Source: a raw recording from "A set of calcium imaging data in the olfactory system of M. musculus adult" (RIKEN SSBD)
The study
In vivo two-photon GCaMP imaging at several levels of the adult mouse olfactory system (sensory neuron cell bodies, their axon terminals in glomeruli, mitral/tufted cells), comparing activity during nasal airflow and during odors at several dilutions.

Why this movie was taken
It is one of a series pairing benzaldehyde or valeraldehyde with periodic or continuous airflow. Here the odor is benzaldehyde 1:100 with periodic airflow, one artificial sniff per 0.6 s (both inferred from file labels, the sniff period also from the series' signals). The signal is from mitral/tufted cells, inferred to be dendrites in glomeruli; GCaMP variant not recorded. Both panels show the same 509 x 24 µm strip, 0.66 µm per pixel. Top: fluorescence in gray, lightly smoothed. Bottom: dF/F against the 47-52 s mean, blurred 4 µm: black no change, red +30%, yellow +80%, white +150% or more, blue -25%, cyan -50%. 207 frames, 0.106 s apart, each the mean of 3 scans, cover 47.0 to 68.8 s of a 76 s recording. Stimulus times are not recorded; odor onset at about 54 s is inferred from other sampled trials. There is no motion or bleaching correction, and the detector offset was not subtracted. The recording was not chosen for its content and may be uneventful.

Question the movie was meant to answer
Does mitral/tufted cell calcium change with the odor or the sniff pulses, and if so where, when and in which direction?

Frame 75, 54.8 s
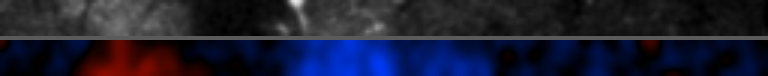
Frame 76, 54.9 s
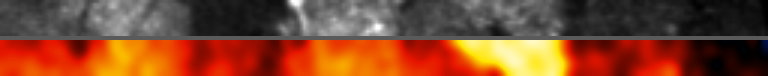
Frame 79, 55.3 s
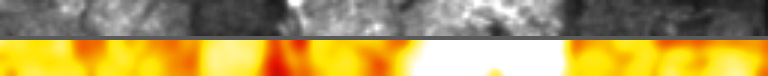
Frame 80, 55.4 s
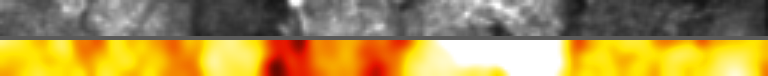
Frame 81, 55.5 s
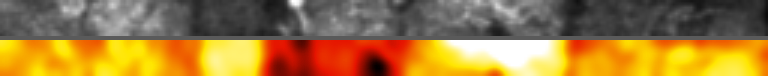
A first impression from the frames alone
The first glomerulus to respond to benzaldehyde is also the first to fail, and falls below baseline while odor still drives its neighbour. Frames: at 54.8 s this glomerulus alone rises (about +10%), one frame before the rest. It reaches about +75%, drops to near its mean by 58.1-58.4 s and turns negative from about 59 s. Tissue a few micrometres away stays near +70% until about 60.9 s. After odor it sits near -20 to -25% until about 66 s. Established: strongly stimulated sensory neurons can adapt or enter depolarisation block, and interneurons can suppress glomerular output. Inference: earliest onset plus fastest collapse would fit a high-affinity receptor overdriven at 1:100, rather than a weakly tuned glomerulus. The notes describe the divergence but do not link it to the onset lead. Lateral inhibition from the still active neighbours is the main alternative.

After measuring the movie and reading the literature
Odor-specific quiet period in single glomeruli
In one imaged strip of mouse olfactory bulb, a glomerulus excited by benzaldehyde faded within about three seconds, fell below baseline while its neighbour was still active and stayed quiet for about five seconds after the odor, whereas after valeraldehyde a different glomerulus went quiet; the cause was not tested.

What could not be tested comes first: no dilution series, axon imaging or GABA block is available, so the overdriven high-affinity receptor is an untested idea, and the measurements here give it no support.

What is seen: glomerulus B rises to +78% at benzaldehyde onset, reaches half by 56.4 s and zero by about 58.4 s, and is at -11% late in the odor while tissue across a sharp border is at +66%. It stays near -25% after odor and returns to baseline by 68-69 s. The gray panel shows the same, and the best image shift is zero. Averaging, blur or excerpting would not create this, though the offset and the +150% cap distort sizes.

What fails: B is not the first to fade; E is faster in 2 of 2 benzaldehyde movies. B, C and D cross +20% within 0.03 s of one another in both, well inside one frame. B's peak is among the smallest, lowest of six ROIs in 66 and second lowest in 65.

The other movies show the same field. B dips below baseline during odor in 5 of 5. The lasting post-odor suppression is odor-specific: B in 2 of 2 benzaldehyde and 0 of 3 valeraldehyde movies; C in 3 of 3 valeraldehyde and 0 of 2 benzaldehyde movies. Under periodic airflow the quiet glomerulus also nearly loses its sniff rhythm, B to 0.06 of baseline in one trial and C to 0.05-0.15 in two.

Several measurements oppose a simple reading. After benzaldehyde A and E also lose rhythm (0.51, 0.29) and D does later (0.26), so the loss is deepest in B but not exclusive. C responds as early and more strongly to benzaldehyde without going quiet, and D never collapses. An indicator near its floor would show little rhythm anyway. B's dip under valeraldehyde ends with the odor, which fits inhibition.

I favour a mixture: inhibition or lost drive during odor, plus a glomerulus-odor-specific after-effect from sensory adaptation or local inhibition (about 50%). Inhibition alone, partly from outside the strip, is the main rival (about 35%).

The source text was not available; its Figure 8 or S8 may plot these traces. The nearest opened paper, PMC8059884, already reports adapting and suppressed mitral/tufted responses that follow glutamate input and vary by odor. What I did not find is the odor-dependent post-odor quiet with weakened airflow rhythm. It rests on one field, two odors and five trials, three of them usable for rhythm.

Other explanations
(a) Lateral or feed-forward inhibition, including slow inhibition from glomeruli outside the strip, about 35%. For: B below baseline only while valeraldehyde is on (3/3); E also collapses under benzaldehyde (2/2). Against: 5 s persistence with visible neighbour A silent; odor-specific site.
(b) Receptor-level inhibition or residual odor, about 12%. For: B in 65 keeps falling to -40% at 68-69 s; F stays at +17 to +24% after benzaldehyde. Against: B is excited first.
(c) Movement, focus or bleaching, about 3% for movie 66. Against: zero best shift and full recovery of B by 68-69 s. Weaker in 65, where registration gives about 2 display px (under 1 source px) and pattern correlation 0.69-0.77 after onset; correlation also drops in 66 (0.84-0.97), 69, 70 and 71, expected from activity but not separable from focus change.
(d) Onset lead: sniff phase, 0.106 s frames and threshold choice are enough to explain the lead over C and D.

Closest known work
Nearest: PMC8059884 (opened in passages), glutamate and calcium imaging on mitral/tufted dendrites. Same: transient, strongly adapting and suppressed responses that vary by glomerulus and odor, more adaptation at higher concentration, calcium suppression usually with glutamate below baseline; the authors list sensory adaptation, receptor inhibition and reduced external tufted drive. Left as new: only the seconds-long post-odor quiet with reduced sniff rhythm at an odor-dependent site, not found in the passages read.
PMC11908152 (passages): sensitive mitral/tufted glomeruli respond less at high concentration; concentration rather than time, explained by inhibition.
PMC4585128 (passages): glomerular habituation after 30 s odor is peripheral; measured on later odor responses.
PMC12236928 (passages): early glomeruli suppress later ones, which does not predict an early glomerulus collapsing.
PMC8578712, PMC6597857: abstracts only.

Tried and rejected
Clear B lead over C and D: not found with sniff-corrected half-rise or a common threshold. First to fail: E is faster. Strongest or earliest response predicts silence: rejected for benzaldehyde. Rhythm lost in B alone after benzaldehyde: rejected, A and E drop too and D later. My first draft made the last two claims too strongly. Two scripts failed partway and were rerun with fixes. Rhythm was not assessed in 65 and 69, which have continuous airflow.
Processing: averaging 3 scans limits timing to 0.106 s; the detector offset shrinks dF/F; the 4 µm blur can mix pixels at borders but not across ROIs; clipping at +150% hides D's size; the excerpt ends at 68.8 s, so recovery of B in 65 and of C in 69-71 is cut. None of these would create B's fall and return, which the gray panel also shows.

